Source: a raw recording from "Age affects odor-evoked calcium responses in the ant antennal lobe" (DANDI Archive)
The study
The authors use volumetric two-photon imaging in living clonal raider ants (Ooceraea biroi) to ask whether odour coding in the antennal lobe differs between young, nurse-like ants (about two weeks old) and older, forager-like ants (about two months old). Ants received five general odorants, two alarm pheromones or paraffin oil solvent; odours were at 3% or 48%.

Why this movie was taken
It is one trial of many in that comparison, not chosen for what it shows. A 20-day-old clonal line B worker (young group) received 48% propionic acid, a general odorant, triggered from 2.4 to 7.4 s. GCaMP6s reports calcium in Orco-positive olfactory sensory axons in the glomeruli. Right antennal lobe; up is lateral, right is anterior (the picture may be rotated or mirrored). Top row: mean of 4 planes 25-70 µm deep; bottom: 4 planes 85-130 µm deep. Left: fluorescence, contrast set separately per row; right: dF/F against the first 3 volumes (dark grey no change, brighter a rise, black a fall). 40 volumes, 1.21 s apart, 0 to 47.18 s; 0.385 µm per pixel. Only 8 of 33 planes are used, so some glomeruli are missed. Planes are aligned in x and y only; depth shifts can cause flicker or mottling, and bleaching slow dimming.

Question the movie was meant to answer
Does calcium in the glomeruli change when the odour is given, and if so where, when and for how long?

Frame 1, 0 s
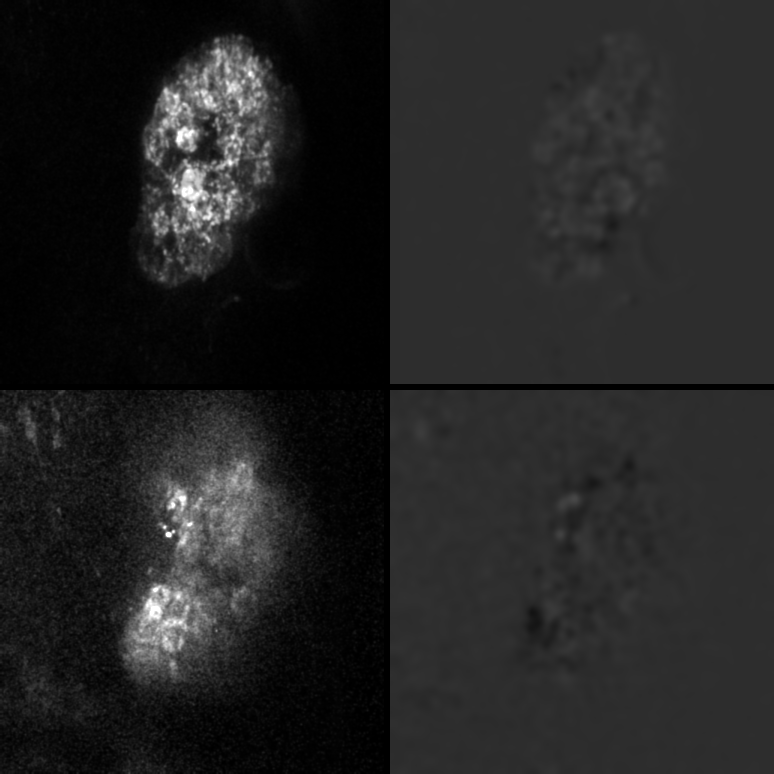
The ant's right antennal lobe is at rest before the odour, its Orco-positive sensory axons holding their baseline calcium. These axons come from neurons in the antenna. In insects generally, neurons sharing a receptor converge on the same glomerulus, where they synapse onto projection neurons and local interneurons; clonal raider ants have roughly 500 glomeruli. An odorant that opens the receptor-Orco channels makes the neurons fire, and calcium entering their terminals brightens GCaMP6s, so the signal reports sensory input rather than the lobe's output.

The superficial planes show densely packed, mottled axon terminals around a patch with little label, probably unlabelled neuropil or a tract. Two especially bright clusters beside it may hold more axons, more indicator or higher resting calcium; brightness alone cannot separate these. Deeper terminals form two looser groups, blurred by scattering tissue. The dF/F is nearly flat, as expected because this volume helps define the baseline; the faint mottling fits noise or slight depth shifts.

The trial asks which glomeruli respond to 48% propionic acid, triggered at 2.4 s, and for how long. In flies, many acids are detected largely by ionotropic receptors that do not need Orco, so input through these axons could be sparse.

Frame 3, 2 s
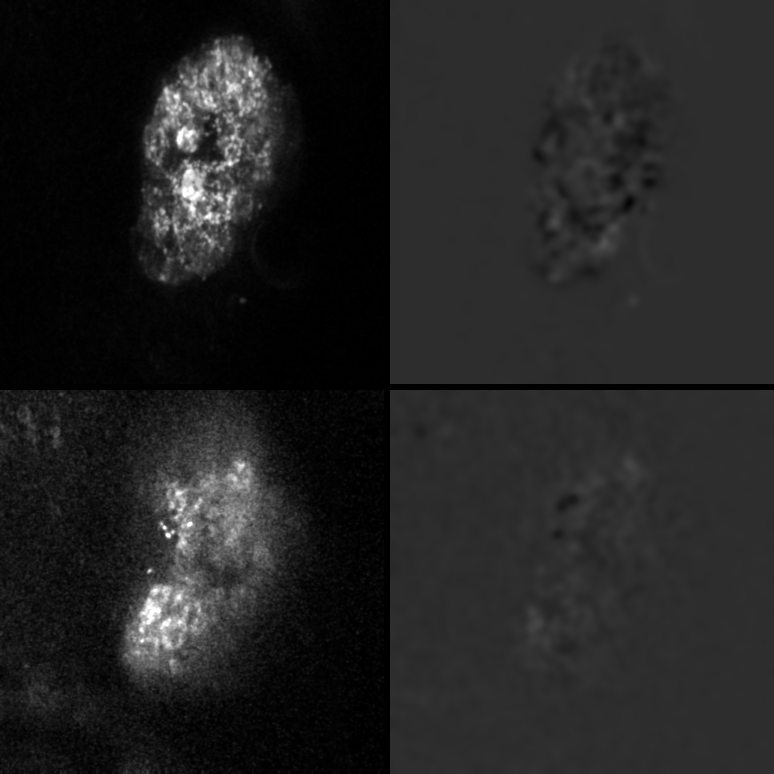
The sensory axons show no recognisable odour response yet. In the superficial planes, small rises and falls in dF/F sit side by side across the lobe instead of filling a discrete glomerulus, and the pattern differs from the one a volume earlier. In the deeper planes, some spots simply swap sign. Unequal calcium changes in neighbouring glomeruli could look mottled too, but the fine texture of the terminals has changed, and so has labelled tissue outside the lobe. The brain therefore probably shifted slightly in depth, as happens in living insects when muscles contract or haemolymph is pumped, bringing different axon segments into the planes.

This volume falls right at the trigger, and the odour must still reach the antenna, open receptors and drive spikes into the terminals. It also belongs to the dF/F baseline, so any very early response would be partly subtracted. A convincing response should fill a glomerulus coherently and outlast this flicker.

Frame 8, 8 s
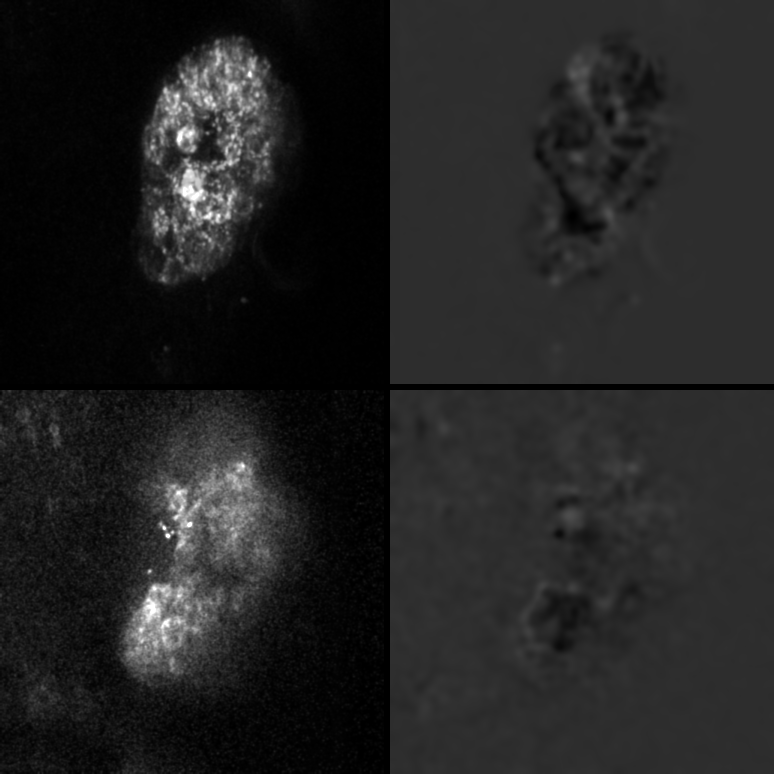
The sensory axons now show a more coherent change, mostly a fall in calcium signal rather than a rise. While odour was being delivered, the superficial flicker gave way to a dark patch in the medial half of the lobe, which deepened from about 7% below baseline at 4 s to 19% at 7-8 s. In the deeper planes, the medial terminals dimmed by nearly 10%. An odorant can lower terminal calcium by suppressing spontaneous firing at its receptors, as shown in flies (PMC5676773); in flies, GABAergic local interneurons also act on these terminals by presynaptic inhibition. Either could act here, but neither is shown.

A superficial patch at the lateral edge began to brighten at about 5-6 s, within the odour period, and is now nearly 10% above baseline, making it a candidate activated area. A rounded deep spot has come and gone since 4 s, so it is less convincing. The superficial axon texture still matches its baseline about as well as the baseline volumes match one another, so a depth shift is a weak explanation there; it remains a stronger one in the deeper planes, where a strand-like bundle came into view. Bleaching alone would not make such patches.

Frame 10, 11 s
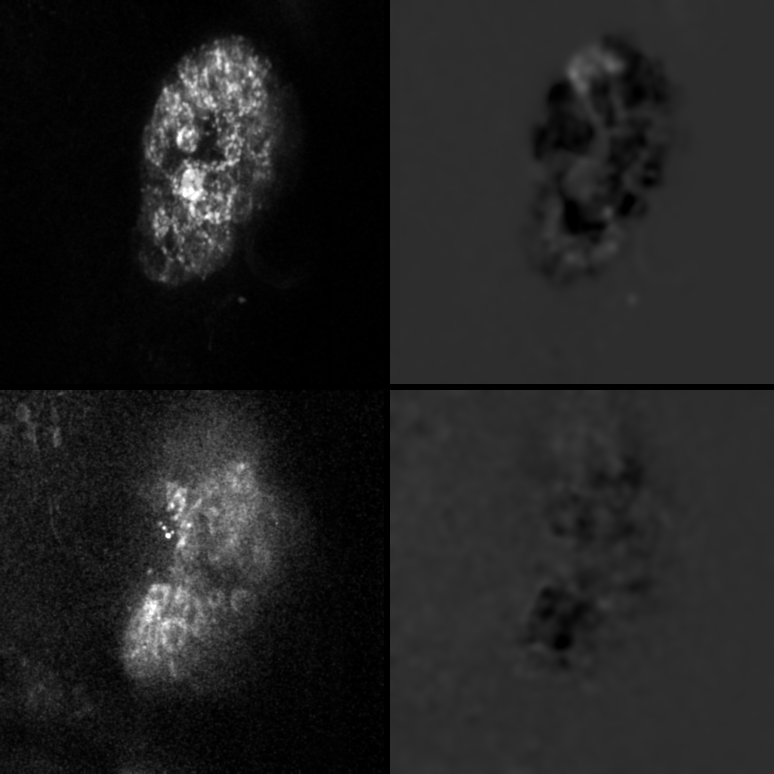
The sensory terminals keep losing calcium signal more than 3 s after the odour command ended, and the fall now reaches more of the lobe. In the superficial planes, the medial dark patch persists while compartments along the posterior and anterior margins darken step by step. The bright cluster just lateral to the medial patch stays near baseline, so the dimming is uneven, unlike simple bleaching. Lingering suppression of receptor firing or presynaptic inhibition could spare some glomeruli this way.

The lateral patch brightens and widens over both volumes, to about 17% above baseline, making it the better candidate for activation. It began to rise during delivery; continued growth would need lingering odour or slow receptor activity. The rounded deep spot I proposed as a second candidate vanished within one volume and was probably flicker.

The superficial axon texture remains as close to its baseline as before the odour, so displacement does not easily explain the fall there. In a second trial of this ant with the same odour (rec_16036936), a closely similar map of dark compartments and a bright lateral patch appears at this time. Depth drift still competes in the deeper planes, where ring-like terminal outlines and fine strands have become clearer.

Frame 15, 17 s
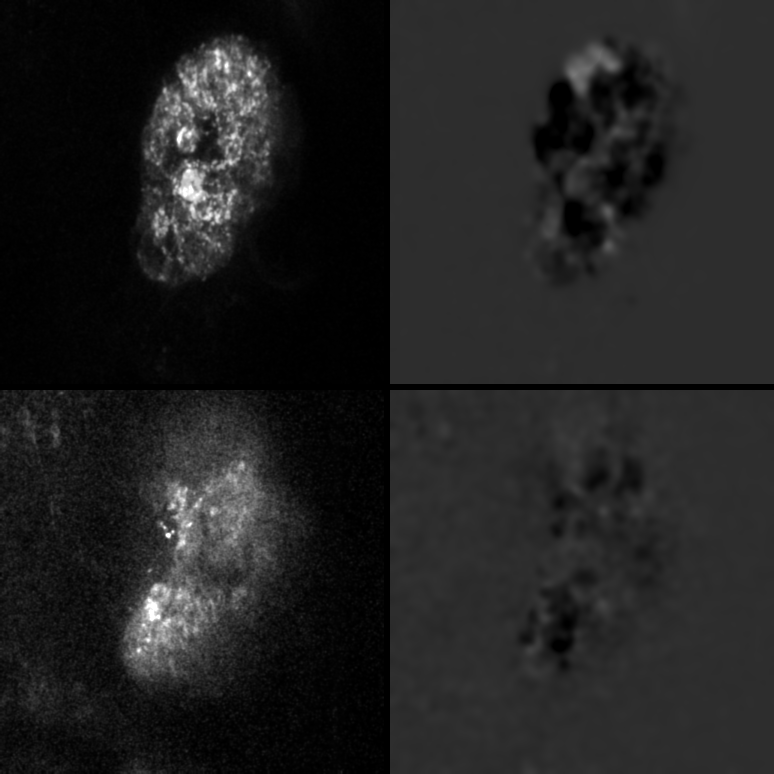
The sensory axons settle into a lasting pattern of lowered calcium signal, still present about 10 s after the odour command ended. In the superficial planes, the posterior compartments darken further until about 15 s and then hold near 23% below baseline; the medial patch stays dark and the bright cluster between them stays near baseline. The posterior compartments lose brightness while keeping almost the same fine axon texture, which favours a real calcium decrease over displaced terminals. Prolonged suppression of receptor firing, perhaps helped by lingering odour, could do this.

The lateral patch reaches its brightest, almost 30% above baseline, at about 16 s and is little lower now. Persistence does not rule out activation: in this ant's 4-methyl-3-heptanone trial, a much stronger deep response also outlasted its 5 s odour by many seconds. Two small spots anterior to the medial dark patch brighten faintly from 16 s.

In the deeper group, the ring-like outlines fade while a cluster of bright terminals reappears near its baseline level. The motion in these planes is therefore more probably intermittent or partly reversing than a steady drift.

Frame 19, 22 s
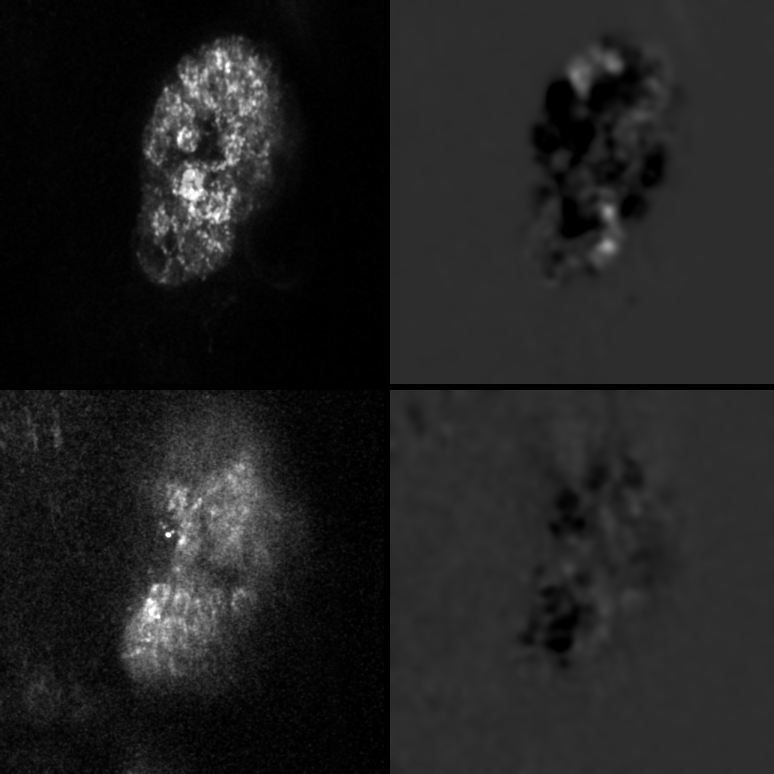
The sensory axons keep their lowered calcium signal in the posterior compartments and the medial patch more than 14 s after the odour command ended, while the terminals along the anterior-lateral margin return to near or slightly above baseline. Suppressed receptor firing could wear off in some glomeruli before others, but uneven tissue displacement would look the same.

The two small superficial spots on the anterior side of the medial dark patch now brighten clearly. The more medial one strengthens at 18 s, weakens at 19 s, peaks at 21 s and fades slightly. Because a speck outside the lobe brightens in the same two stronger volumes, this flicker is probably at least partly tissue movement. The other spot climbs more steadily to 21 s and does not follow the speck. Similar late spots appear beside the medial patch in the second trial with this odour, so a slow network effect or delayed firing is possible, though a direct receptor response starting this late would be unusual.

Deep medial terminals darken again and look streaked, so the deeper tissue is still shifting. The lateral patch has slipped from its peak near 30% to about 20% above baseline, the first sign of a slow decay.

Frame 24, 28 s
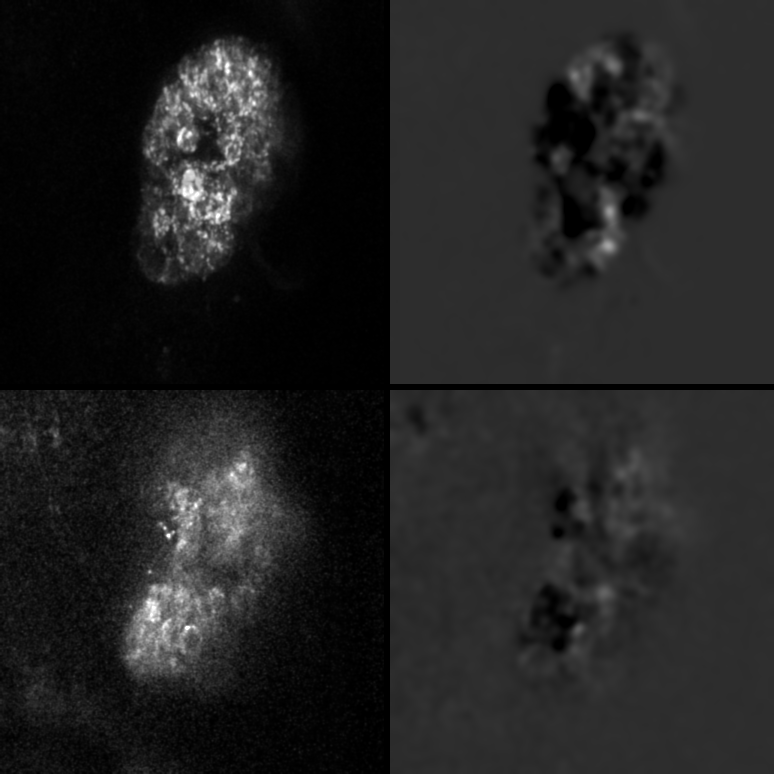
The sensory axons hold their lowered pattern more than 20 s after the odour command ended, but the candidate activation is fading. The lateral patch has declined unevenly to around 13-22% above baseline, from its peak near 30% at 16 s. A rise that began during delivery, peaked late and now decays slowly fits a long odour response better than a fixed displacement. The superficial posterior compartments and medial dark patch remain low, with no clear return. A 5 s odour would usually be expected to leave calcium recovering by now, unless odour lingers or receptors stay inhibited; yet the posterior axon texture is still largely preserved, so displacement alone remains a poor explanation.

Of the two spots anterior to the medial patch, the more medial rises and falls rather than following a time course: it weakens at 23 and 27 s and strengthens at 24 and 28 s. The other weakens clearly only at 27 s. Movement probably contributes to both dips.

In the deeper planes, a ring-like terminal outline appears within the medial group at 28 s as lateral terminals brighten. Different axon segments are probably entering the planes, so this is not convincing late activation.

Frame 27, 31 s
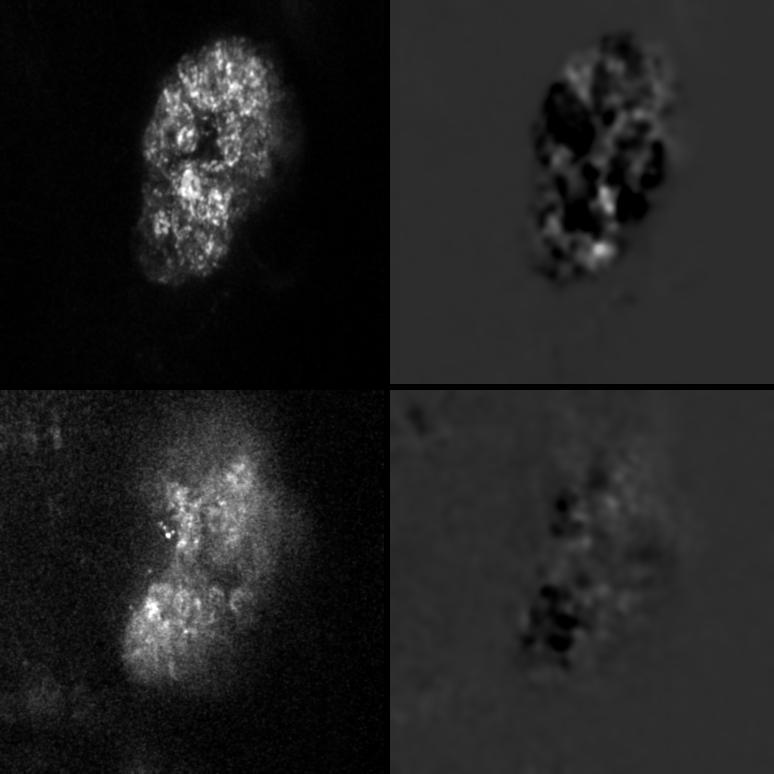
The sensory axons keep their lowered signal in the posterior compartments and the medial patch, about 24 s after the odour command ended, but at 31 s finer dark spots break up the superficial pattern along the anterior margin and around the medial patch. The terminals look streakier in that same volume, and in the deep medial group the ring-like outline is lost. Such abrupt change in both depths fits a brain shift better than new inhibition of many glomeruli, and it is the first large change in superficial axon texture of the trial.

The more medial of the two spots beside the medial patch behaves differently. It brightens and widens until 30 s and remains bright at 31 s, although the speck outside the lobe, present at 29 and 30 s, has gone. That loosens the link I drew between them. Spontaneous firing is possible, but displaced axons could also stay in view, and a direct odour response starting this late is unlikely.

The lateral patch stands at about half its peak at 29-30 s and dips further at 31 s. Only that last step coincides with the shift, so the slow decline before it can still be read as calcium recovery.

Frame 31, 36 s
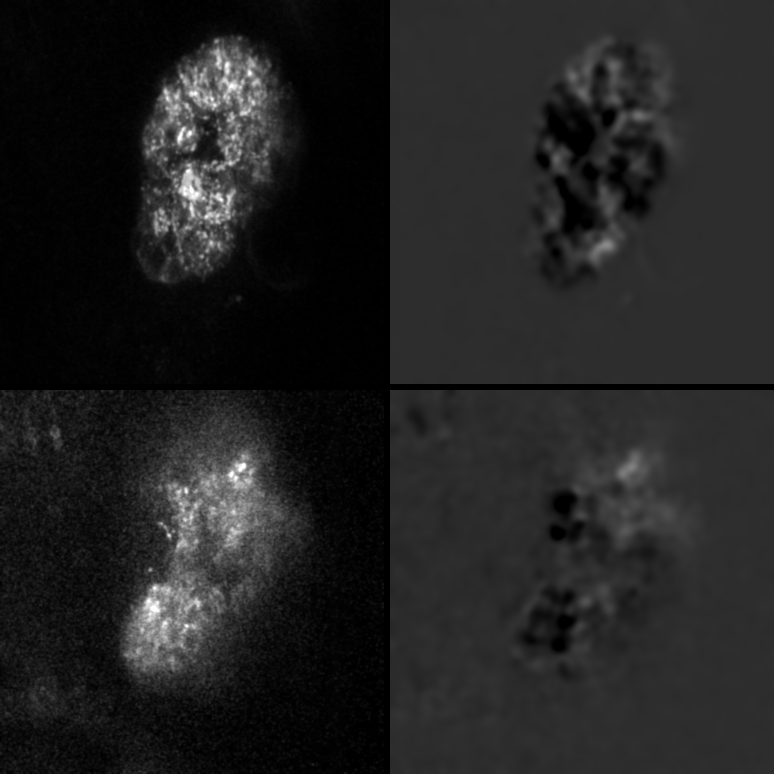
The sensory axons keep their lowered calcium signal in the medial patch and the main posterior compartments almost 29 s after the odour command ended, but part of the superficial fall eases. The anterior margin moves from about 20% to 11% below baseline between 31 and 36 s, and the most lateral of the posterior compartments also recovers much of its loss. Receptor firing may be returning there, although the recovery follows the 31 s shift and could be displaced axons.

Many of the fine dark spots from 31 s soften by 33 s. Inhibition spreading over many glomeruli is unlikely to come and go within one volume, so this supports a partly transient brain shift. The medial spot that brightened until 30 s also weakens and stretches at 33 s, then partly recovers, which makes spontaneous firing there less convincing.

In the deep lateral group, terminals at the anterior-lateral end brighten from 33 s and are brightest at 36 s, while two spots on the group's posterior edge darken. Local firing could raise the first, but it is far too late for a direct odour response. Paired gain and loss, with bright puncta appearing and a curved strand outside the superficial lobe becoming visible, more probably mean the tissue has tilted or shifted in depth.

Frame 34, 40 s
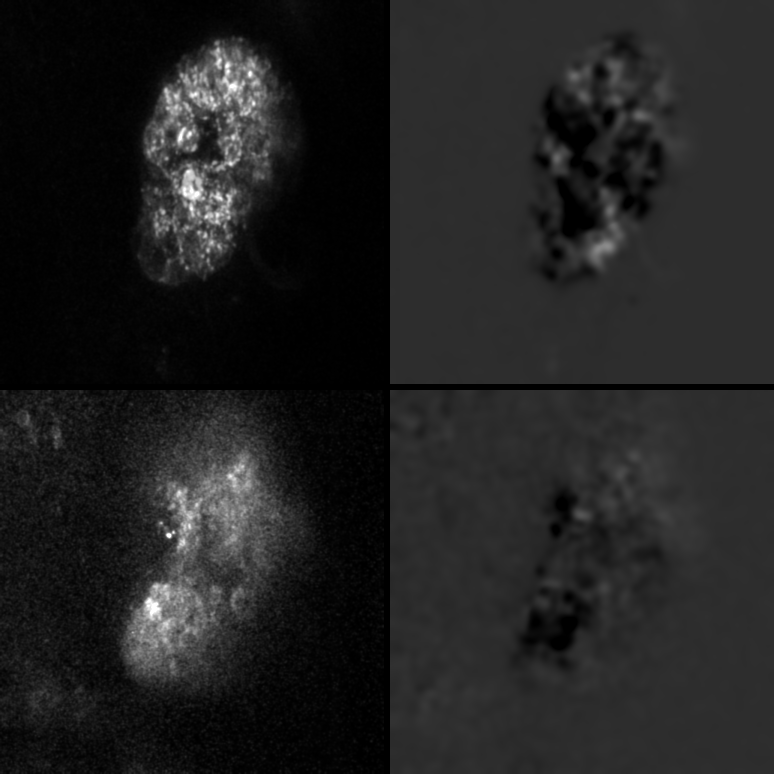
The sensory axons still show lowered calcium signal in the superficial posterior compartments and medial patch, nearly 33 s after the odour command ended. The deep pattern holds through 38 s, then rearranges over the next two volumes. Terminals at the anterior-lateral end of the deep lateral group lose most of their brightening, and the dark spots on that group's posterior edge shrink, while those in the deep medial group enlarge and merge.

A brief burst of spontaneous firing could fade from GCaMP6s at about this speed, but it would not also redraw the anatomy. By 40 s a ring-like outline reappears beside the medial group, one punctum sharpens by the lateral group, and labelled structures outside the lobe change too. The brain has therefore probably moved in depth again, partly undoing the earlier shift.

The superficial spot anterior to the medial patch dips at 39 s and is brighter and wider at 40 s. It looks like continuing fluctuation, so I would not call it an odour response.

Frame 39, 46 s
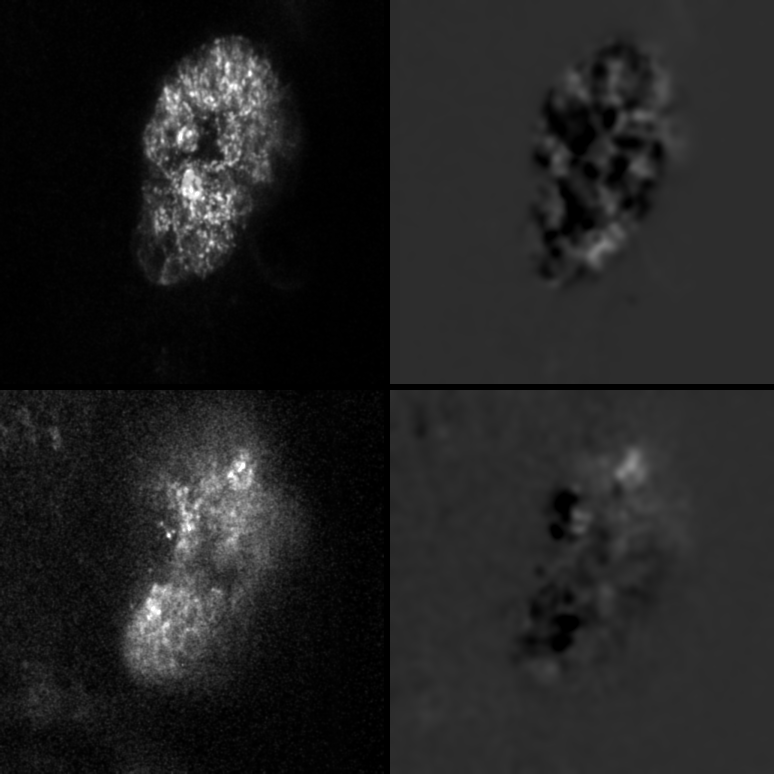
The deep sensory axons appear to alternate between two positions in depth rather than fire in bursts. In the deeper planes, terminals at the anterior-lateral end of the lateral group brighten at 41 s, stay bright to 44 s, fall almost to baseline at 45 s and are bright again at 46 s. The medial group darkens broadly in the same 45 s volume and partly recovers with them. The 45 s pattern closely repeats that at 40 s, even in ring-like outlines outside the lobe. GCaMP6s would not normally lose and regain signal this fast, so intermittent brain movement, perhaps from muscle or haemolymph pumping, is more likely. The 40 s change therefore looks like one swing of a recurring motion, and the burst of firing I considered there is now less likely.

The superficial posterior and medial falls persist about 39 s after the odour command ended, as does the bright spot anterior to the medial patch. The anterior margin is back near baseline except in the 45 s swing. The lateral patch, the best candidate activation, has also returned close to baseline, completing a slow rise and decay.

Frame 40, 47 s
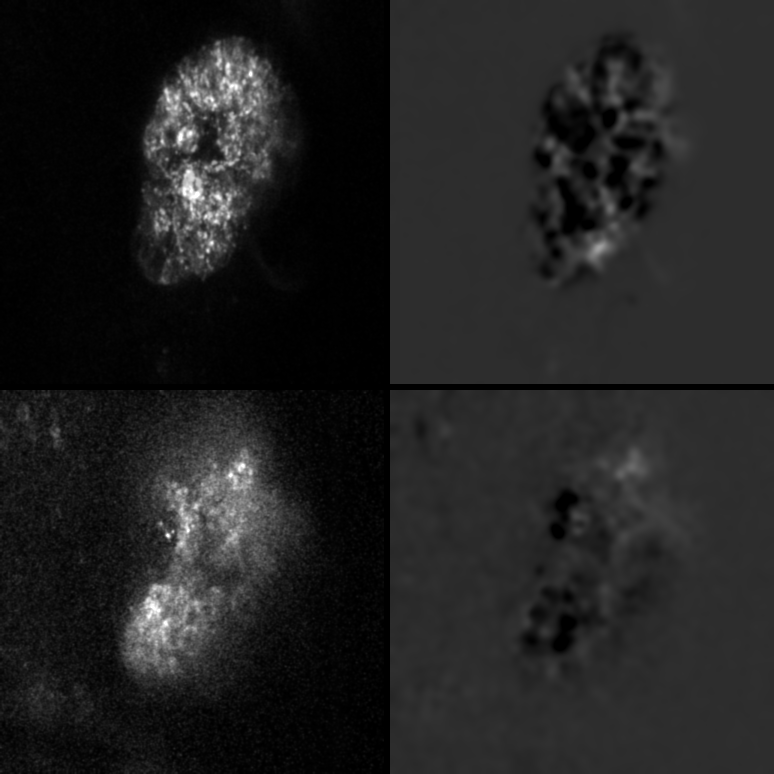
The sensory axons end the trial without fully returning to their starting pattern, almost 40 s after the odour command ended. The superficial posterior and medial falls persist at just over 20% below baseline, while the anterior margin and lateral patch are near baseline. The bright spot anterior to the medial patch becomes more compact and slightly brighter. At the anterior-lateral end of the deep lateral group, terminals dim by nearly half but stay above baseline. Decaying calcium could do that in one volume, but a curved strand outside the superficial lobe sharpens at the same time, so another small depth shift is more likely.

Across the trial, the lateral patch gave the one coherent rise that began during the odour, peaked at about 16 s and then decayed slowly. The superficial fall also began during delivery and spread for several seconds after it. Both recur in a second trial of this ant with propionic acid, so they are probably evoked by the stimulus, as a weak activation with wider suppression. The medial fall also appears with 4-methyl-3-heptanone and is less specific. Weak Orco-dependent excitation would be plausible for an acid, but most planes are unused and further activation may have been missed.

